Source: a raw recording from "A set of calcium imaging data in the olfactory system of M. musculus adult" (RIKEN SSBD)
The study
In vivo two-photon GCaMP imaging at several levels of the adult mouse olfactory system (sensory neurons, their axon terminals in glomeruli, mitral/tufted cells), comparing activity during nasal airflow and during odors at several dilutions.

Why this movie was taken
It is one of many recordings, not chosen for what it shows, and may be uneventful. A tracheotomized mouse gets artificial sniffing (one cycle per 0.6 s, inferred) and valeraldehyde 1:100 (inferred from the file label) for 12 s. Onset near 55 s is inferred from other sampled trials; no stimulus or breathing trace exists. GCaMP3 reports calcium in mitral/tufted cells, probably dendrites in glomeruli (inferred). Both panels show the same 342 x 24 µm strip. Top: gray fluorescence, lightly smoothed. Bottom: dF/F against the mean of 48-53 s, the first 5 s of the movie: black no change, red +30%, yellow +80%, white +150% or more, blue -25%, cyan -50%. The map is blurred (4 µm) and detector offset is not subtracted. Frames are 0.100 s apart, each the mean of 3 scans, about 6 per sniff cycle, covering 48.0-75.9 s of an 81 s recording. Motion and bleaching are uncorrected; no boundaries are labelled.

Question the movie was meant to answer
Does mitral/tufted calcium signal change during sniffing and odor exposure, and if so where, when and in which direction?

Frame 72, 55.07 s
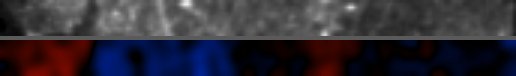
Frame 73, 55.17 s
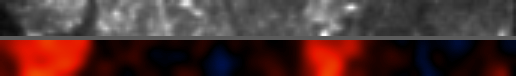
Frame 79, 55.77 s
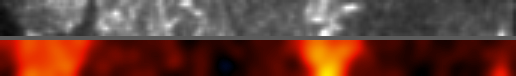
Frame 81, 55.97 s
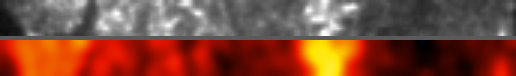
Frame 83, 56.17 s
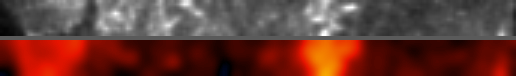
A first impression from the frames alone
Odor advances one glomerulus within the sniff cycle and breaks its synchrony with its neighbour. Seen: before odor the two regions beat nearly together. At 55.07 s the gap dendrites rise while the first compartment is in its trough, and at 55.97 s they are already easing while the first compartment still rises. The notes measure a shift of about 60 ms (40-70 ms in four recordings) that mostly reverses after odor. The dark-profile dendrites respond more strongly in dF/F but barely shift, so advance does not simply follow response size. Inference: stronger receptor drive reaches threshold earlier, or feed-forward inhibition truncates the crest. Timing could therefore carry odor information separately from amplitude.

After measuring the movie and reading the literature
Odor makes one glomerulus pulse earlier each sniff
During valeraldehyde, the calcium pulse in one patch of mouse olfactory-bulb dendrites comes about 50 ms earlier in each artificial sniff, in 4 of 4 recordings of one field, while the two other clearly beating patches keep their timing; this is real, but odor-evoked timing shifts of this kind are already the published result of the likely source study.

The cause of the effect below could not be tested: there is no airflow trace, raw-rate scan, other odor or dilution, or sensory-axon recording among the available movies. What follows is one field, one odor, four recordings.

Each artificial sniff makes several dendritic regions brighten and dim together. Before odor, the dendrites left of the dark gap (G), the first compartment right of it (C1) and the dark-profile dendrites (D) beat within 36 ms of one another. The pump, at 0.600 s per cycle throughout, serves as a clock. On that clock, valeraldehyde makes G's cycle 61, 57, 57 and 43 ms earlier in the four recordings, each with a confidence interval well above zero. C1 and D show no clear advance in any of the four. G returns by 46-58 ms afterwards. G leads C1 in 71 of 72 odor cycles and 39 of 92 others, and the advance stops at the gap.

One measurement narrows the claim. The dim right region, beating weakly and roughly in antiphase, also advances in two of four recordings. G is the only one of three clearly beating regions to shift, not certainly the only one in the strip.

The processing did not create it. Simulated scan averaging with a decaying floor returns zero as zero within 6 ms and 50 ms as 46-51 ms. The colour panel, uninverted gamma and the core of G give the same answer. In-plane motion at the sniff rate is at most about 0.2 um, although it rose near G during odor in two recordings; axial motion is unmeasured. An indicator effect would need several-fold faster decay in G alone. The reader's example frames are weak, since 55.07 s is odor onset and D rises too.

On mechanism the reader is partly right. Response size alone does not set the shift: D responds more than G in three of four recordings without advancing. A crest cut short is not enough, because the rise moves more than the fall (61 against 40 ms), within coarse sampling. Earlier receptor input to G is my inference, consistent with glomerulus- and odor-specific input latencies (PMC8059884). A mitral-rich G is an alternative, since putative mitral cells advance by about 60 ms with odor and tufted cells do not (PMC7378796).

Nothing here is new in kind. The dataset very probably belongs to Iwata, Kiyonari and Imai 2017, which I could not open; PMC12506969 reports its result, airflow-driven oscillations of stable phase that odors shift. Whether this strip is plotted there remains unchecked.

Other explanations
1. Indicator kinetics (about 0.05). A 56 ms shift needs G's effective decay to fall from 0.3-1 s to about 0.08-0.12 s. D, with a higher floor in 3 of 4, does not shift. Deconvolution with one shared decay leaves the lead at 38-51 ms, but that is a weak test: a shared linear filter cannot change relative phase. An epoch-specific decay change in G alone is not strictly excluded.

2. Sustained floor or trend (under 0.02). Each third of the odor gives the same phase; the simulation with a decaying floor recovers 0 as 0 within 6 ms.

3. Motion (about 0.03). In-plane cycle-rate motion is at most 0.09 native px (about 0.2 um). Against my reading: the largest value, lateral motion in the gap+G window, does rise with odor in FOV1_25 (0.018 to 0.090) and FOV1_22 (0.005 to 0.030), though this estimate is itself affected by brightness changes in G; it is 0.018 in odor in FOV1_24, where the advance is the same, and the core of G shows the full shift. Axial motion cannot be measured.

4. C1 delayed instead: rejected as the main cause (0 of 4 clearly); in FOV1_24 a 13 ms delay of C1 may add to the relative lead.

5. Earlier cutoff only: not favoured, since half-rise moves more than half-fall in 3 of 4 (67/48, 66/48, 71/33, 41/29: in fact all 4), within coarse sampling. Inhibition that also acts on onset is not excluded.

6. 'Larger response is earlier' across glomeruli: contradicted by D in 3 of 4. Within G it is untested.

7. Mitral-type against tufted-type dendrites: possible contributor (about 0.2); putative mitral cells advance and putative tufted cells do not (PMC7378796). Similar baseline phases of G, C1 and D (within 36 ms) argue weakly against.

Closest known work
Nearest opened: PMC7378796. Putative mitral cells fire earlier during excitatory odor (269 to 207 ms after inhalation), putative tufted cells keep timing (150 to 160 ms). Same direction and size; differs in patch recording, natural breathing and sorting by cell type, not glomerulus.

PMC12506969 (opened passages): summarises Iwata et al. 2017 (no PMC id, not opened), the same phenomenon in the likely source dataset.

PMC8059884 (opened passages): glutamate input to mitral/tufted dendrites has glomerulus- and odor-specific latency; supports an early-input cause; differs in slow single inhalations.

PMC12236928 (opened passages): earliest-activated glomeruli and their output cells encode identity; differs in preparation and no rhythm shift.

PMC3610170 (opened passages): sniff-locked mitral/tufted calcium; no phase-shift passage found.

Left as new: nothing in kind; only the numbers for this field and the side-by-side contrast of G and D.

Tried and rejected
- Advance read from frames 72 and 81 alone: rejected (odor onset; single small steps).
- C1 delay as main cause: rejected.
- Floor, trend, gamma, clipping, colour mapping and 3-scan averaging: none reproduces it.
- Shared-kernel deconvolution: lead survives, but the test is weak by construction.
- 'Only G shifts': narrowed, because the dim right region also advances in 2 of 4.
- 'Mid' region: cycle 1-5%, phase unreliable, not used.
- G falls about 25% below baseline after odor in all four: not pursued.

